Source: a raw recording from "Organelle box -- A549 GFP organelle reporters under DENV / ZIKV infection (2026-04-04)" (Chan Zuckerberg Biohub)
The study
Live A549 human lung adenocarcinoma cells, each well carrying one GFP-tagged organelle marker, were imaged in 3D every 6 h on a spinning-disk confocal, either uninfected or after adding dengue or Zika virus. The collection lets organelle reporters be compared across these conditions; nobody chose this field for what it shows, and it may be uneventful.

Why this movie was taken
It is one of nine fields from the dengue well (D2); fields may overlap and are not independent replicates. Left: GFP-tagged EDC4, a P-body marker, as the archive's maximum projection, which may not span the cells' whole depth; gamma 0.7, fixed contrast, brightest parts can saturate. Right: label-free phase, one plane, reconstructed from brightfield. Scale 0.352 µm per pixel. Five frames, at 0, 6, 12, 18 and 24 h after the first; filming began a few hours after virus was added, dose not given. No channel reports which cells are infected. Bleaching, drift and focus are uncorrected, and cells can move, divide or detach unseen between frames. Zika (D3) and uninfected (D1) wells were filmed the same way.

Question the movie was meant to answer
In a dengue-exposed well, what happens over 24 h to the EDC4-GFP signal and to the cells' number, shape and condition, if anything?

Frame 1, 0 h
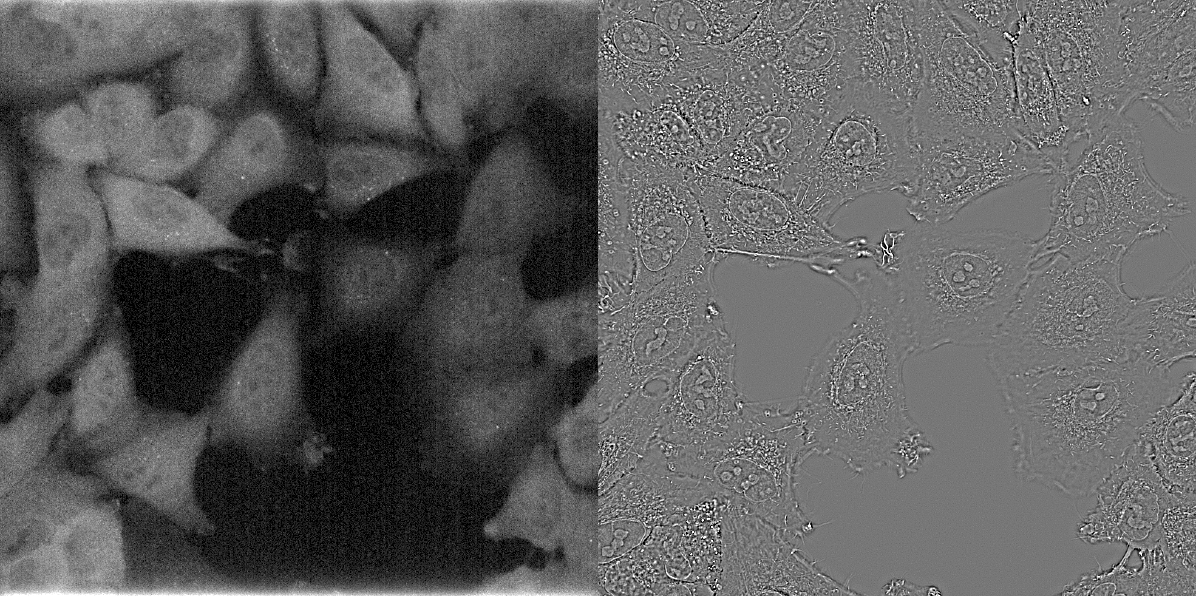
These A549 lung epithelial cells form a patchy sheet, and each carries GFP-tagged EDC4, the scaffold that links the decapping enzyme DCP2 to its activator DCP1. In human cells generally, EDC4 exchanges between a dissolved cytoplasmic pool and P-bodies, condensates of untranslated mRNA and decay factors that grow or dissolve as mRNA leaves or enters translation. Dengue replicates its RNA genome on ER membranes in the cytoplasm, and work on related flaviviruses describes P-body loss and recruitment of their proteins to replication sites, so the experiment asks whether EDC4 redistributes and whether the cells survive.

At this point most EDC4 is in the diffuse pool: it fills the cytoplasm, is somewhat weaker in many nuclei, and gathers into only a few small puncta per cell, probably P-bodies. Cells differ in overall signal, which could reflect expression or thickness, since the flattest cells beside the gaps look dimmest. The cells look healthy, well spread and adherent, with clear nucleoli and granules, probably vesicles and mitochondria, around the nucleus. Cell-free gaps give them room to migrate or divide, and small ragged fragments at the gap edges are probably remains of dead cells. Nothing yet identifies infection; a few hours after exposure, little visible damage would be expected.

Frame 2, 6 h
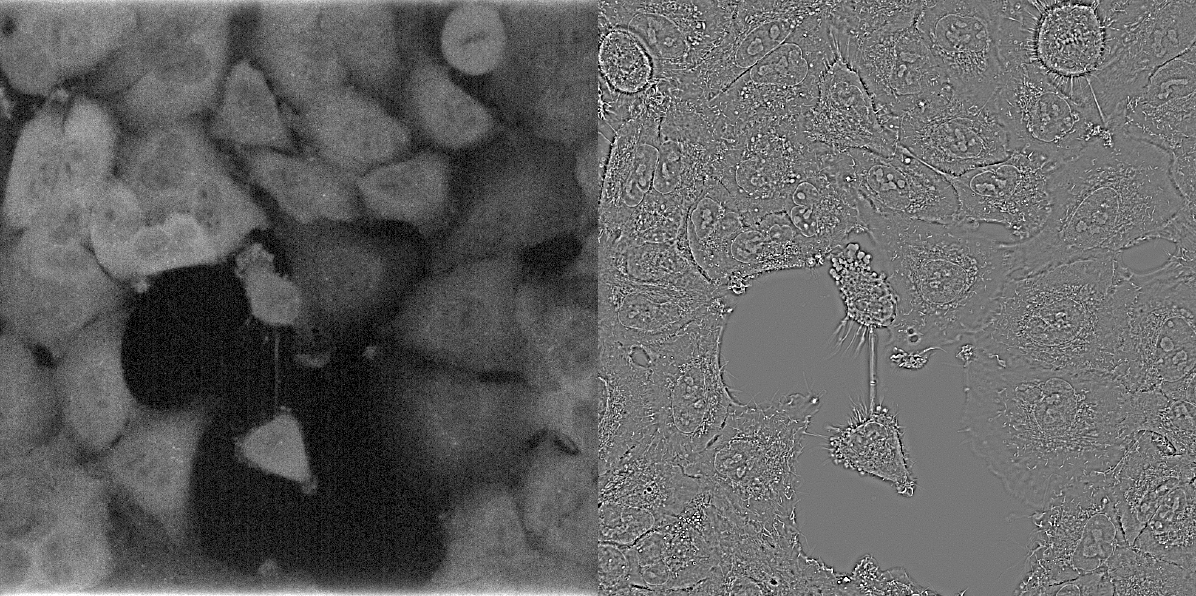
The population is still growing and moving, with no sign of widespread virus-induced death. The elongated cell between the two large gaps has gone, and in its place two compact cells are joined by a thin, straight thread, about 30 µm long, that contains EDC4-GFP. They are probably its daughters, still joined by a stretched cytokinetic bridge as they crawl apart, although the division fell between frames. Fine spikes, probably retraction fibres or filopodia, and blebs on the upper cell fit post-mitotic respreading, but stress could also cause blebbing. Two other cells have rounded up. The one at the upper right is in metaphase: its chromosomes form a bar that excludes EDC4-GFP, retraction fibres anchor it, and EDC4 is otherwise even with no obvious puncta. The other is probably mitotic too, though no chromosome bar shows. Neighbours have closed the upper gap by spreading or migrating.

EDC4 remains mostly diffuse, and fewer puncta stand out, even in spread interphase cells that are not dividing. P-bodies may be dissolving, which would fit flavivirus infection, but focus, noise and cell turnover could also hide such faint spots, so this is tentative.

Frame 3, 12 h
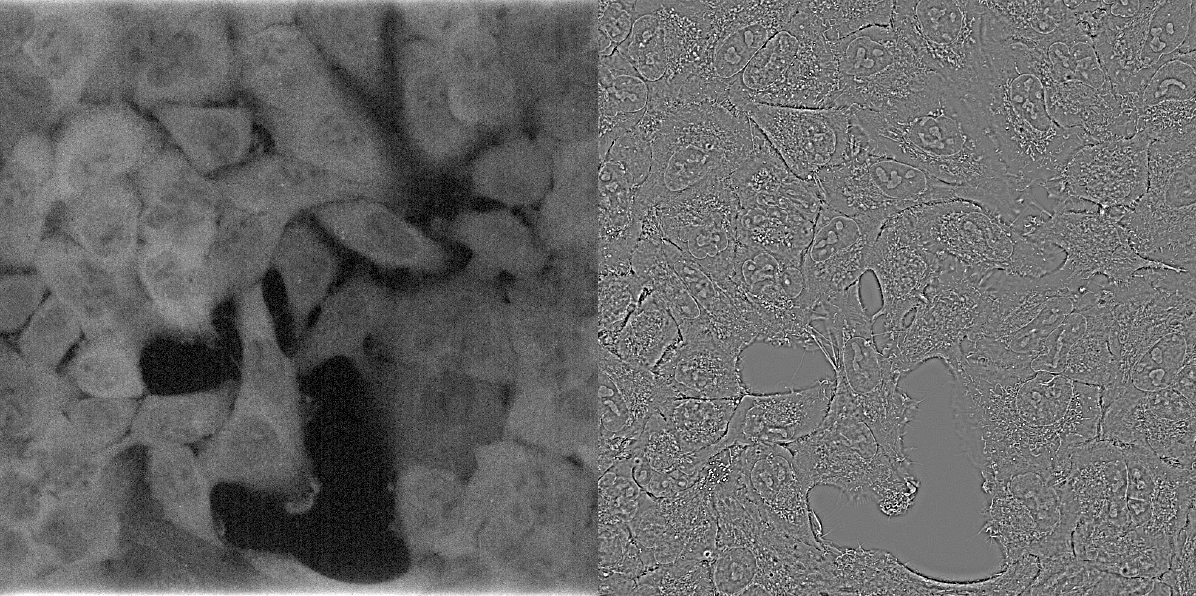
The sheet is filling in and its cells are recovering from division, with no sign of widespread virus damage. The thread has gone, and the strip between the shrinking gaps is now flat, spread cytoplasm with two nuclei. These probably belong to the daughter cells, respread and close together. No boundary shows between them in the EDC4 signal, so one binucleate cell formed by bridge regression is also possible. Such respreading supports the earlier post-mitotic reading of the blebs over stress. Where the two cells had rounded up, only flat cells remain, which fits completed mitosis, though detachment and replacement cannot be excluded.

EDC4 stays diffuse and is excluded weakly from many nuclei. Puncta are scarcer again, at roughly a third of their 6 h density per cell area; a few faint ones persist, including in the spindle-shaped cell above the gaps, so P-bodies have not dissolved completely. The diffuse pool is about as bright as before in both typical and bright cells, so the scarcer puncta do not reflect an overall loss of EDC4, although slight defocus could still hide them. No EDC4 has visibly gathered at perinuclear sites where dengue would replicate.

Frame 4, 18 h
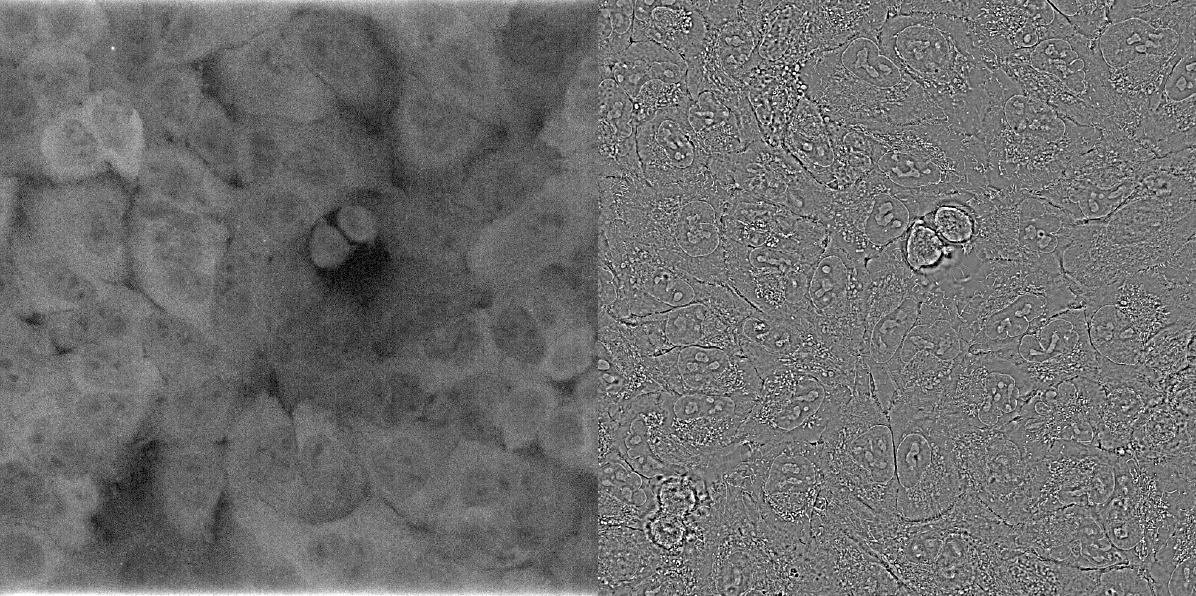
The epithelium has closed its large gaps, the opposite of what widespread virus-induced cell loss would cause. Neighbouring cells have spread or migrated into the space, and thin lamellae probably account for the remaining dim EDC4 areas, where phase shows cell texture. Where the binucleate-looking strip lay, two cells now meet at a clear boundary. If these are the same cells, separate daughters are more likely than one binucleate cell.

Division probably continues: near the former spindle-shaped cell, two small, smooth, rounded cells touch, like daughters late in mitosis or just after it. A second rounded pair at the lower left is rough and granular, so blebbing during division and early death both remain possible.

EDC4 is still diffuse, weaker in nuclei and especially nucleoli, with only rare puncta. It shows no new perinuclear gathering. Scarce P-bodies remain compatible with infection, but do not demonstrate it; faint ones could be lost in noise or defocus.

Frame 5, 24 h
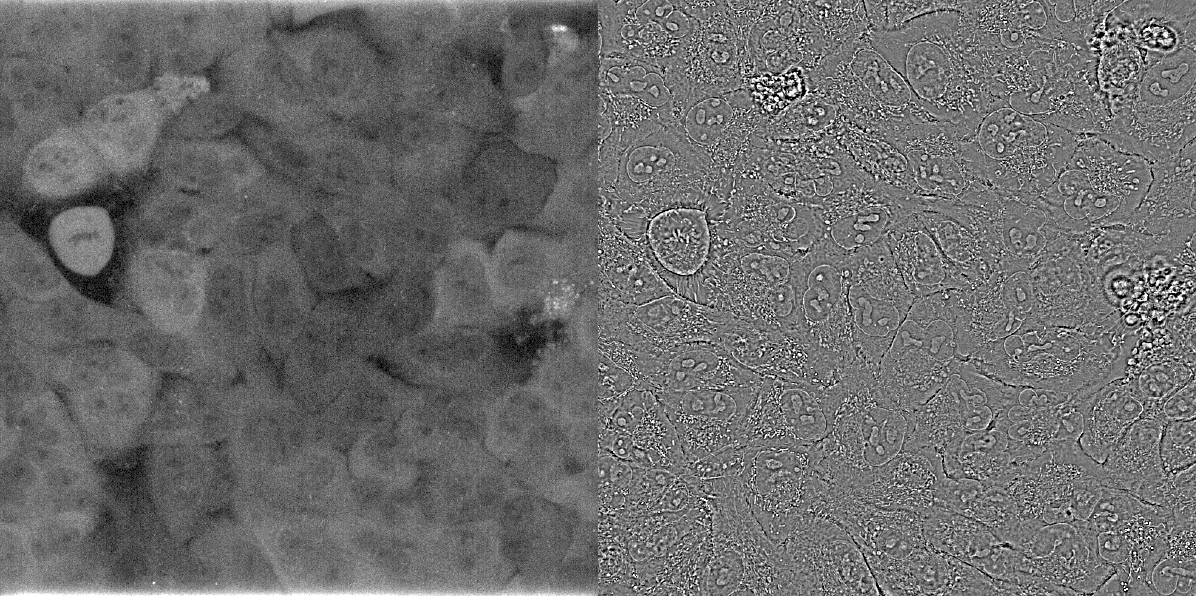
Division continues in the closed sheet, but death is now more apparent. One cell has rounded up in metaphase: its chromosomes form a bar that excludes EDC4-GFP, and retraction fibres anchor it across the space left by its rounding. Its brighter EDC4 signal probably reflects its thickness. EDC4 fills the cell evenly, as in the 6 h metaphase cell and as expected if P-bodies dissolve in mitosis, as reported in other human cells [PMC3534667].

Clusters of rough, vesicle-like fragments, some rich in EDC4-GFP, have appeared at three sites, two near the right edge. They look like blebbing, dying cells or their remains, and could have drifted in. Dengue could kill cells this late, but crowding or ordinary turnover could too. Both rounded pairs have gone and flat cells occupy their places, which fits respreading daughters, though detachment remains possible.

In most cells EDC4 remains diffuse, with no clear perinuclear gathering. Puncta are still sparse but somewhat more frequent than at 18 h, so there is no steady, progressive loss; P-body recovery or better focus could explain this. Over 24 h the sheet filled in despite limited death. Without an infection marker, neither the scarce P-bodies nor the death can be assigned to dengue.

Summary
EDC4 scaffolds mRNA decapping and, in human cells generally, exchanges between a diffuse cytoplasmic pool and P-bodies. Here the diffuse pool dominated throughout. At 0 h the spread A549 cells held a few small puncta each, probably P-bodies, and bordered open gaps. By 6 h fewer puncta stood out. An elongated cell had been replaced by two compact cells joined by a thin thread, probably daughters on a cytokinetic bridge, and two other cells had rounded up, one of them in metaphase. By 12 h the cells in the daughters' place had flattened and the gaps had shrunk; by 18 h spreading, migration and probably division had closed the large gaps. Two rounded pairs at 18 h were gone by 24 h. At 24 h another cell was in metaphase, with EDC4 excluded from its chromosomes, while rough fragment clusters at three sites suggested limited death. Puncta were scarcest at 12 and 18 h and partly returned by 24 h. Diffuse EDC4 kept nearly the same brightness in cells, with only a slight fall at 24 h that bleaching or flattening could explain. No perinuclear gathering of EDC4 appeared.

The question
The movie answers this partly. The population's fate is fairly clear: cell-free area fell from about 20% of the field to none by 18 h, visible nuclei roughly doubled, from about 30 to about 60 by rough count, most cells stayed spread and adherent, and cells were in mitosis at 6 and 24 h. Probable death was local and most evident at 24 h. EDC4 stayed mainly diffuse. Detectable puncta per cell area fell about fivefold between 0 and 12–18 h, then recovered to about half their starting density at 24 h, but they lie near the noise and defocus weakens the comparison. The frames show neither marked EDC4 redistribution nor widespread cytopathic damage. Two uninfected fields also filled their gaps with mainly diffuse EDC4; they did not show this dip in puncta and had less rough debris at 24 h. Another dengue field showed no comparable dip either, so the dip was not general in the dengue well. The frames do not show whether dengue caused any change, because infected cells are unmarked, the dose is unknown and few fields were compared.

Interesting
1. At 6 h the probable daughters were linked by a straight, EDC4-containing thread about 30 µm long. This could be a cytokinetic bridge stretched by migration, with abscission delayed; a tunnelling nanotube or retraction fibre is less likely. Moderately sure. Imaging every few minutes with labelled tubulin and a midbody marker would test it.

2. The metaphase cells at 6 and 24 h show even EDC4 and no obvious puncta, as reported for mitotic P-body dissolution [PMC3534667]. The rounded shape could hide faint puncta, and interphase puncta are also rare, so confidence is low to moderate. Following cells through mitosis with full z-stacks and a second P-body marker, such as DDX6, would test it.

3. At 24 h some fragment clusters were among the brightest EDC4 structures. Dying cells may pack cytoplasmic EDC4 into blebs, or thick, autofluorescent debris may only look enriched. Death is fairly likely; true enrichment is uncertain. A caspase reporter, a volume dye, untagged cells and staining for dengue NS3 or double-stranded RNA would separate these and link death to infection.

